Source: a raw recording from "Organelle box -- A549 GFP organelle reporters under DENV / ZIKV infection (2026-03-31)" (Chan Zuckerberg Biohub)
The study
Live A549 human lung adenocarcinoma cells, each well carrying one GFP-tagged organelle marker, were imaged in 3D every 6 h on a spinning-disk confocal, in two uninfected wells, one Dengue-virus well and one Zika-virus well. The collection pairs organelle reporters with label-free phase across these conditions.

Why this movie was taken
It is one of 9 Zika fields (well D1) with this marker; it was not chosen for what it shows. Left: GFP-SEC61B, marking the endoplasmic reticulum, as a maximum projection that may not span the cells' whole depth; gamma 0.7, fixed contrast, brightest parts can saturate. Right: one plane of label-free phase reconstructed from brightfield, same field. 0.352 µm per pixel. Four frames, at 0, 6, 12 and 18 h after the first; filming began a few hours after virus was added, dose not given. No channel reports which cells are infected. Cells can move, divide or detach unseen between frames. Bleaching, drift and focus are uncorrected. Fields of one well may overlap and are not independent replicates. Uninfected (A1, B1) and Dengue (C1) movies share the layout and contrast.

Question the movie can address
Do the ER signal and the cells' appearance in phase change over 18 h in the Zika well, and if so how, compared with uninfected wells?

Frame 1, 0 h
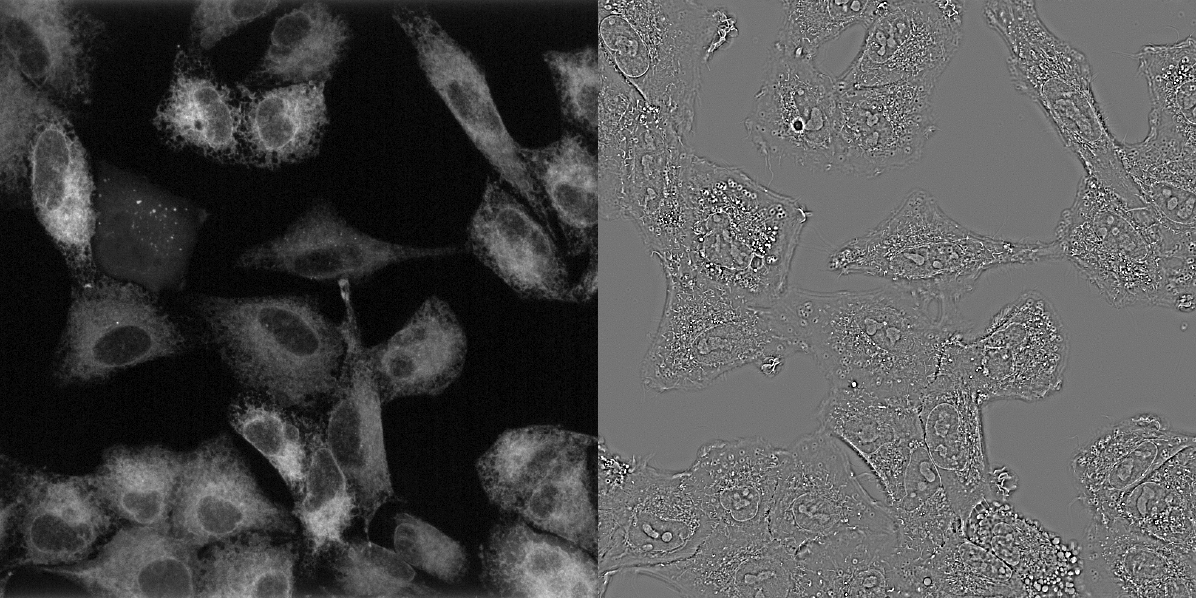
These A549 lung epithelial cells carry GFP on SEC61B, a small membrane subunit of the Sec61 channel that moves new secretory and membrane proteins into the endoplasmic reticulum. The ER is one continuous membrane: the nuclear envelope, dense stacked membrane around it, and a tubular network reaching the cell edge. From other work, Zika translates its polyprotein at this membrane, folds it inward into replication vesicles and assembles virions in its lumen, often gathering remodelled ER beside the nucleus. The movie asks whether such reorganisation, or cell damage, appears over 18 h.

At this point most cells look intact. They are spread and attached, with distinct nuclei and nucleoli in phase, and SEC61B outlines the nuclear envelope and thins into a lacy periphery. ER signal already differs between neighbours: a few cells hold bright ER packed to one side of the nucleus. Uninfected fields show the same one-sided ER at this time, so it need not be infection; varied expression, cell thickness or ER crowding around the centrosome would do. One large cell shows only faint, diffuse signal with puncta, yet is packed with vesicles in phase; it probably expresses little reporter, and its puncta may be autofluorescent lysosomes. Faint, diffuse cells also occur in uninfected fields. Another cell, near the lower cluster, is coarsely granular and knobbly at its margin, which could mean stress or respreading after division. Neither can be attributed to Zika.

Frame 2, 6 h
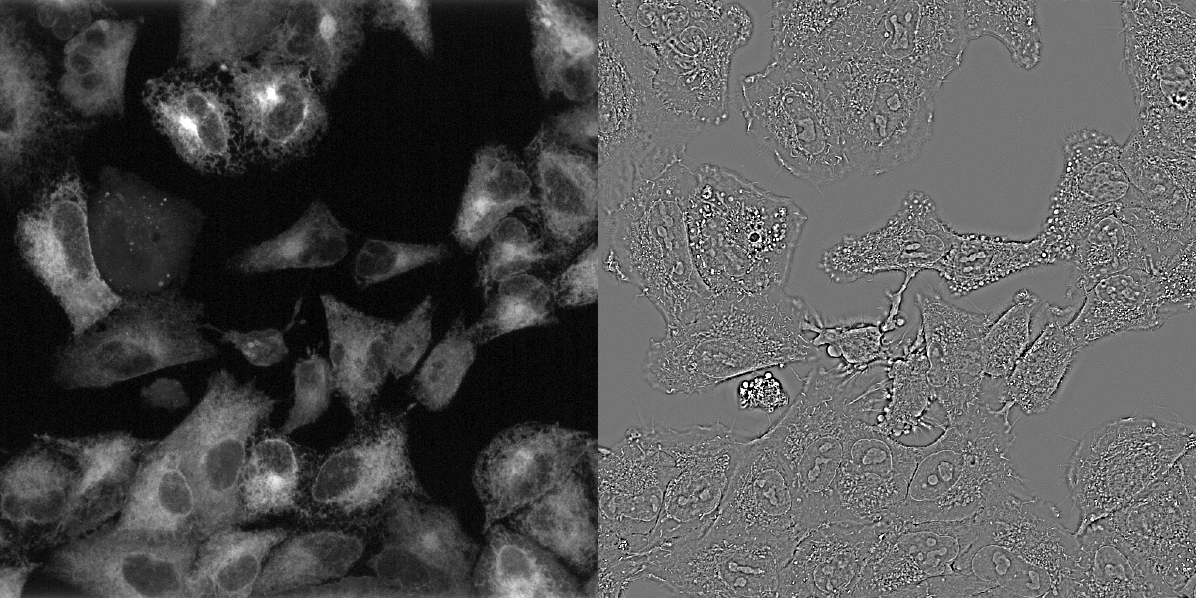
In several cells the ER is gathering into a dense mass beside the nucleus. In the upper pair, the bright SEC61B patches present at 0 h are now compact and much brighter, while lacy tubules still reach the edge; the cell just beyond them and one in the lower cluster show similar foci. Zika is known to compact the ER around the nucleus by about 12 h after infection in another human cell line (PMC8699624), but ER crowding around the centrosome, thicker cells or rising reporter expression could look alike. Most neighbours keep an evenly spread network, and the density of compact ER spots across this field still lies within the range of uninfected fields, so any response is confined to a few cells.

The population is also turning over. The lone spindle-shaped cell has been replaced by two smaller joined cells, probably daughters of an unseen division. Nearby, one cell has shrunk onto thin retraction fibres, and a small, heavily vesiculated round body with faint SEC61B signal is probably dying or dead. Where the coarsely granular cell lay there is now a flat, equally dim cell with a large lobed nucleus, possibly the same cell respread. The vesicle-packed, weakly expressing cell remains attached, so its vacuolation is not rapidly lethal.

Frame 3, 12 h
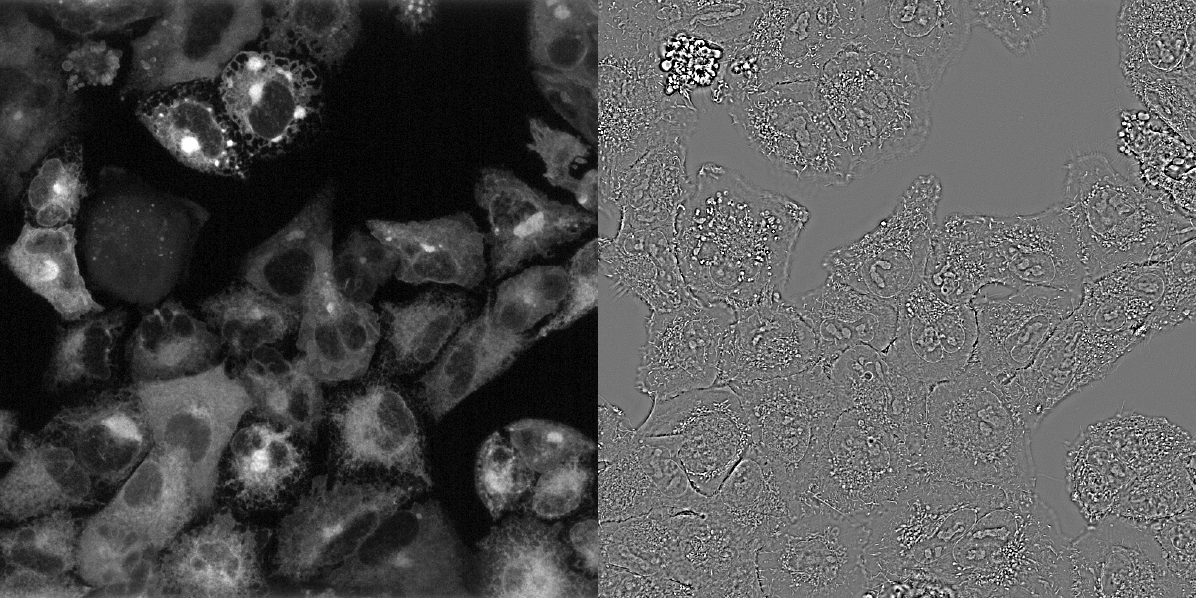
SEC61B-bearing ER is now condensing beside the nucleus in many cells, not just a few. Sharply bounded masses, often lodged in a nuclear indentation, have appeared in cells that had an even network or diffuse haze at 6 h. The density of compact SEC61B spots has risen about sevenfold since 0 h, while uninfected fields with the same reporter stay flat. Culture time or the reporter alone is therefore an unlikely cause. The masses fit the perinuclear replication compartments and bean-shaped nuclei known from Zika infection (PMC10754076, PMC8699624), though this movie does not show viral material in them and stress-induced ER whorls remain possible.

In the upper pair, the lacy periphery has coarsened into rings and bright puncta around dark spaces, suggesting vacuoles or swollen ER; one of these cells holds several masses at once. Nearby cells have lost their network to a diffuse haze, and a few contain thin loops or small rounded bodies. The bright lower-cluster cell shows two dark rounded compartments, probably lobes of one nucleus, since phase outlines a single large nucleus there.

Damage and growth coexist. Two cells, near the upper pair and at the opposite margin, are now clumps of vesicles, probably dying, while spreading neighbours have closed much of the central gap. The vesicle-packed cell remains attached.

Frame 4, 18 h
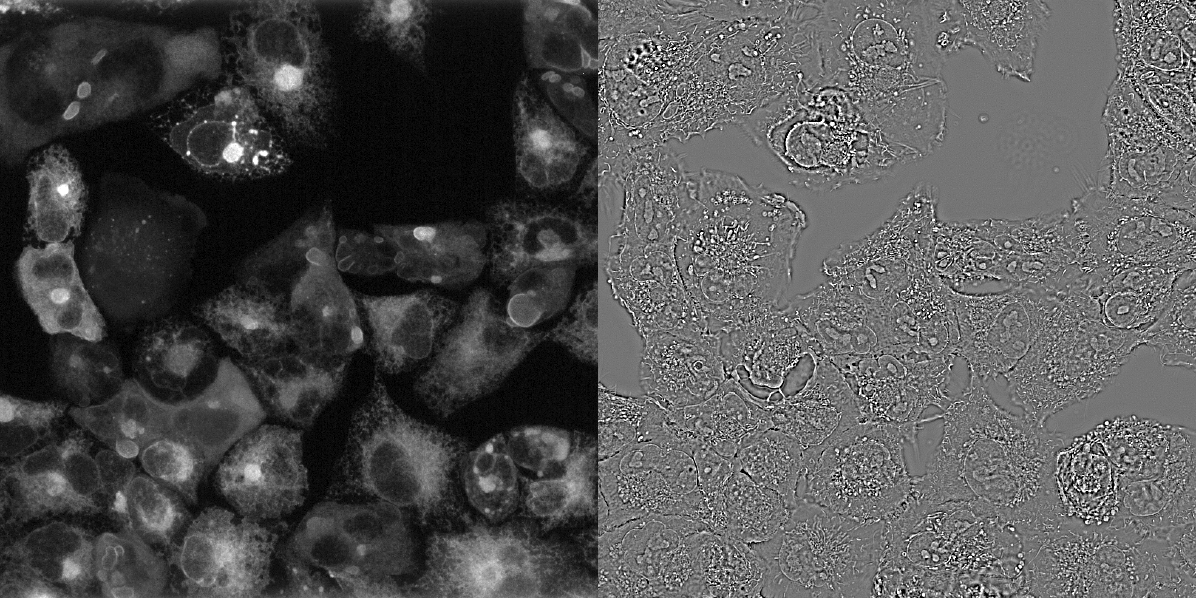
In several cells the ER marker now outlines smooth-edged, rounded bodies, some filled and others hollow. One dim cell already held thin loops at 12 h and now has several. A neighbour has a much larger body, about 12 µm across, but phase shows a nucleolus inside it and this cell had two nuclei at 12 h; it is probably one of those nuclei, now coated or filled by SEC61B signal, not an ER whorl. The smaller bodies, some also outlined in phase, stand out in cells whose remaining signal is diffuse and could be organised ER whorls, ER-wrapped vacuoles or engulfed material. Another Zika field has them too, whereas three uninfected fields with the same reporter do not, so the reporter alone is an unlikely cause. Compact juxtanuclear masses persist elsewhere, one pressing into or overlapping an indented nucleus that looks horseshoe-shaped, while several neighbours keep fine networks.

Damage stays patchy. In the upper pair one cell body has rounded up, its ER drawn into bright globules and strands, beside a dim granular lump. In a tight three-cell group, a cell shows similar globules and a denser phase texture than at 12 h. Both are probably degenerating. The two vesiculated clumps have gone from their places, perhaps detached, though dark granules over a neighbour may be a remnant of one. The vesicle-packed cell remains.

Over 18 h, ER reorganisation spread without wholesale cell loss. Uninfected fields show no such change, which supports infection as the cause, although no channel shows which cells carry virus.

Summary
The ER is one membrane system in which SEC61B-containing channels insert and translocate new proteins; Zika is known from other work to fold this membrane into replication sites. At 0 h most A549 cells were spread and intact, with a SEC61B-marked nuclear envelope and lacy periphery, though a few already held denser ER beside the nucleus, as uninfected cells do. By 6 h this ER had compacted in the upper pair and a few other cells. By 12 h sharply bounded masses had appeared in many cells, while peripheral ER in the upper pair had coarsened into rings and puncta. By 18 h compact masses persisted, and several cells with diffuse SEC61B signal contained smooth, rimmed bodies, the largest of them probably a nucleus. Other cells kept fine networks. A few cells became vesiculated or collapsed, probably dying, while the population spread into gaps and probably divided. Reorganisation was therefore progressive but uneven, and most cells remained attached.

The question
Yes, the ER changes in this Zika field, and it does not change in the same way in three uninfected fields from two wells. The density of compact SEC61B spots rose from about 0.2 to 1.3 per 1,000 square micrometres of cell area by 12 h and stayed near 1.1 at 18 h; a second Zika field rose more slowly, from 0.5 to 1.4. Uninfected fields stayed at 0.1–0.55 throughout, although cells crowded there too. At 6 h the spot density in the Zika fields was still within the uninfected range. Phase changed less sharply: coarse-textured regions grew from about 23% to 37% of cell-covered area, against 13–22% in the uninfected fields at 18 h, though focus could contribute. A Dengue field formed compact masses as well, so these are not specific to Zika. Virus-driven remodelling is the likeliest reading: other work finds Zika replication vesicles clustered on one side of the nucleus in about 80% of infected A549 cells at 24 h (PMC13288479). But infected cells are unmarked and each virus had only one well, so a well effect cannot be excluded.

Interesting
1. *Two ER patterns.* Compact masses often sit within lacy networks, whereas small rimmed bodies at 18 h favour cells with diffuse signal. Both patterns recur in another Zika field and are absent from the uninfected fields, which argues against reporter overexpression alone. They could be different infection stages, or ER stress with stacked membrane or released GFP. The pattern is fairly clear, its cause unknown. Test by correlative electron microscopy, a second ER marker and viral NS3 or dsRNA staining.

2. *Masses in nuclear notches.* At 12–18 h some ER masses lie in or over indented nuclei, including one that looks horseshoe-shaped. Bean-shaped nuclei beside the Zika-remodelled ER are known in an astrocytoma line (PMC8699624), but notched nuclei also occur in the uninfected fields here, so ER may fill existing notches. Confidence is moderate for the association, low for the mechanism. Test with frequent 3D imaging of lamin, tubulin and ER, with microtubule disruption.

3. *ER rings before collapse.* The upper pair shows ring-like ER at 12 h and a collapsed cell at 18 h, perhaps vacuolating death, although which cell collapsed is uncertain over the 6 h gap. Confidence is low. Test with frequent imaging, a luminal ER marker and death dyes.

